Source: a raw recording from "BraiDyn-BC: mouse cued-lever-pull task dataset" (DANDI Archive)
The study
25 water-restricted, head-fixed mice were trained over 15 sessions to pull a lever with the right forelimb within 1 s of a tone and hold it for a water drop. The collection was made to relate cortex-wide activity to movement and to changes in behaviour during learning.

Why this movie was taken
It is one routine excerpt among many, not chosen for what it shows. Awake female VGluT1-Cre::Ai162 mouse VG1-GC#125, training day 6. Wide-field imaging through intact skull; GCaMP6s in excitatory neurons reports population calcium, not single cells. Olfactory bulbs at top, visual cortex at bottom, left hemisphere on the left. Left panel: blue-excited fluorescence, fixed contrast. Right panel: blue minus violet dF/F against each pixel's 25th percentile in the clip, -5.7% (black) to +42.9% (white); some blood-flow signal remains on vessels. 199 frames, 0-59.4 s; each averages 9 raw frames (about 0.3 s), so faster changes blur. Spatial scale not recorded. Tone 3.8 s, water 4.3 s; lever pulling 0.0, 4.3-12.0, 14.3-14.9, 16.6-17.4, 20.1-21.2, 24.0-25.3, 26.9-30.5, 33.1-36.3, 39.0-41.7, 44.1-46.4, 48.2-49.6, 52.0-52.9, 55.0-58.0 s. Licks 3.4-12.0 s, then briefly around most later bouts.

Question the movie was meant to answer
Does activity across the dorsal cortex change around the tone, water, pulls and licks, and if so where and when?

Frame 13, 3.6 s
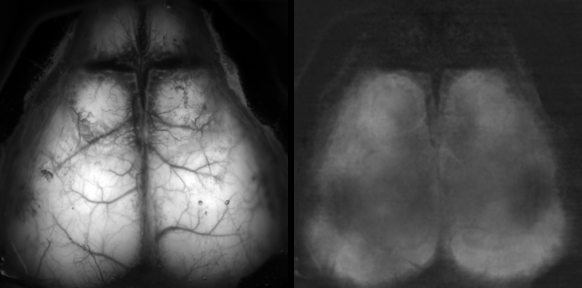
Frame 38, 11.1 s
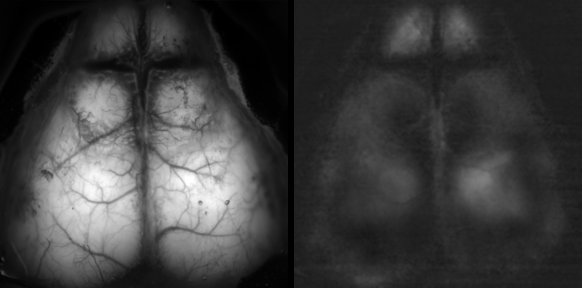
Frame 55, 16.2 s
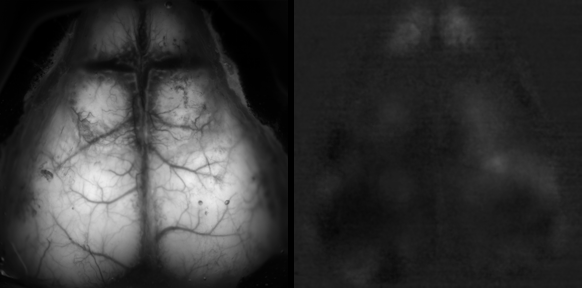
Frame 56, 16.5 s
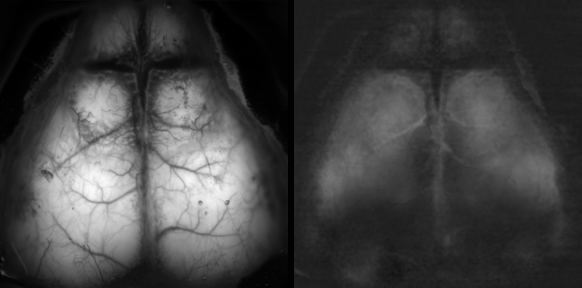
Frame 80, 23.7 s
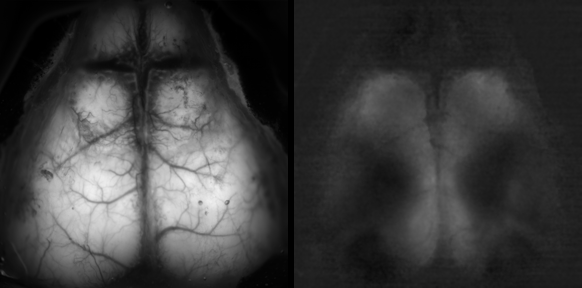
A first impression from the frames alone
Olfactory bulbs brighten late in pulls and dim around frontal surges. Seen: the bulbs are bright when frontal cortex is quiet late in or after movement (8.4-11.7, 21.9, 25.2-25.8, 28.5-30.3, 42.3, 45.6, 53.4, 55.8, 57.6 s). They are at or below reference around frontal rises (3.6, 24.0, 32.7-33.3, 43.8-44.1, 52.5, 54.6, 59.4 s). At 40.5 s both are raised, so the opposition is not strict. The notes report dimming that sometimes starts before the surge, and the same course in raw blue fluorescence. No odour is mentioned in the background. Inference: sniffing may pause or change at action initiation and resume during the hold, or bulb output may be modulated from other brain areas.

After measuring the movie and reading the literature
Smell centre brightens after each lever pull begins
In 11 of 12 well-separated lever pulls the mouse's olfactory bulbs were brighter one to two seconds after the pull began than just before it, a late rise that the dataset's own paper already describes; whether frontal cortex surges also dim the bulbs in this one mouse is unresolved.

What could not be tested comes first. Breathing and pupil are not in these movies, so the cause is open. A further test also went against my initial view that delay alone explains the bulb's opposition to frontal cortex.

What is seen: the olfactory bulbs brighten late in pulling. In 11 of 12 separated pulls the signal is higher 1 to 2 s after onset than just before. All five other movies show the same average rise, from four mice in total, and in all six the bulb trails a parietal patch by 0.3 to 2.1 s beyond a time-shift null. Left and right bulbs agree, the raw blue panel shows the same course, and the implied violet change is small here, though it is half the size of blue in one other mouse. Averaging to 0.3 s and the clip-based reference could hide a short pause or shift the zero level, but could not create a rise locked to pulls.

The opposition is weaker. At zero lag bulb and frontal cortex correlate at -0.29, and the bulb is above reference at some large surges and low at some times with none. A longer pause gives a lower bulb before the next pull, so part of the dimness is the fading of the previous response. None of the three other mice shows opposition; one shows +0.54.

Yet in this mouse delay is not the whole story. Parietal activity with its delay predicts a correlation of only -0.13 here, and +0.08 where -0.27 was seen in another session. Adding frontal cortex improves prediction in 3 of 3 of its sessions and in 0 of 3 other mice, with a negative residual. This may be brief suppression, or merely show that cortex-wide surges do not drive the bulb. A comparison matched for bulb level and slope favours suppression in only one of its three sessions. I put real suppression at 0.3, for this mouse alone.

Breathing or arousal rising after movement is a reasonable but untested cause. Spontaneous fast sniffing changes bulb cells without applied odour, in both directions (PMC6030445), and awake bulb signals follow sniff timing (PMC3610170).

The nearest known result is the dataset's paper: in one example session aligned to pulls, bulb activity matched pupil dilation, which followed pull onset (PMC12307678, Fig. 7 text). The confirmed part is therefore already reported. What remains possibly new is the frontal-linked lowering in one mouse. Nostril tracking from the face videos, across whole sessions, would test it.

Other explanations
1. Sniffing pause at action or lick onset, or top-down suppression: about 30% as a real added component, in this mouse only. For: negative residual in 3 of 3 of its sessions (p<0.01, <0.01, 0.04); matched dip in rec_16130797 (p=0.03; blue p=0.01). Against: matched test not significant in 2 of its 3 sessions; 0 of 3 other mice; the bulb rose at 7 of 7 surges in rec_16130940.
2. Delay alone: about 30% for this mouse, adequate for the other three. Against: a check as above.
3. Shared-surge regression effect without suppression: about 35%; untested.
4. Arousal rather than breathing for the late rise: open. The source paper reports that bulb traces match pupil dilation.
5. Blood flow, motion, scatter: under 5% as main cause. Against: raw blue carries the signal and scatter from frontal cortex would brighten the bulb. For a contribution: implied violet is 12% of blue SD here but 51% in rec_16130940, and the delay is haemodynamic in scale.
6. Slow indicator: explains part of the decay, not the later start than cortex.
7. Licking: lick contacts lead the bulb by 0.9-2.4 s but overlap with pulls; not separated.

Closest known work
Nearest: PMC12307678 (opened, passages): same dataset and task; bulb activity follows pupil dilation after pulls. Left as new: only the frontal-linked lowering in one mouse, which is not established.
PMC6030445 (opened, passages): spontaneous fast sniffing without applied odour depolarised 7 and hyperpolarised 9 of 26 mitral/tufted cells. Same: behaviour-linked bulb change without odour, either sign. Differs: single cells, odour task, no cortex.
PMC3610170 (opened, passages): awake bulb-wide calcium predicted from sniff timing; a caption says each sniff gives a small response in all glomeruli without odour. Differs: odour trials, no lever.
PMC9298976 (opened, passages): in rats, reward-pathway stimulation increases sniffing and motor-cortex gamma before locomotion. Differs: stimulation, electrodes, sniffing leads movement.
PMC7378796 (opened, passages): baseline sniff locking of awake bulb neurons.
PMC4053074 (abstract only): bulb field rhythm follows all breathing rates in rats.

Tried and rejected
Opposition as a general rule: rejected (0 of 3 other mice). Opposition as delay alone in this mouse: not supported after a check. Active dimming by matched level and slope: significant in 1 of 6 movies. Artefact by subtraction, motion or clipping: rejected as main cause. Body-movement load in 2 s bins: r 0.20-0.79, too coarse. Lick suppression: no correlation below -0.04 in this clip, but down to -0.41 before licks in one other mouse and -0.25 in rec_16130804. Limits: 59 s excerpts, regions placed by eye, lags chosen after looking and several tests run, so p values are descriptive. The matched test used only 9 of 10 surges here. In rec_16130804 only 4 onsets qualify and the delayed frontal correlation fails. Averaging 9 raw frames (0.3 s) hides sniff cycles and could blur a short pause; the percentile reference makes 'dim' mean below the clip's own 25th percentile, not below true rest. Neither creates a rise 1-2 s after pulls. Ten literature searches found no report of bulb-frontal opposition in a lever task.

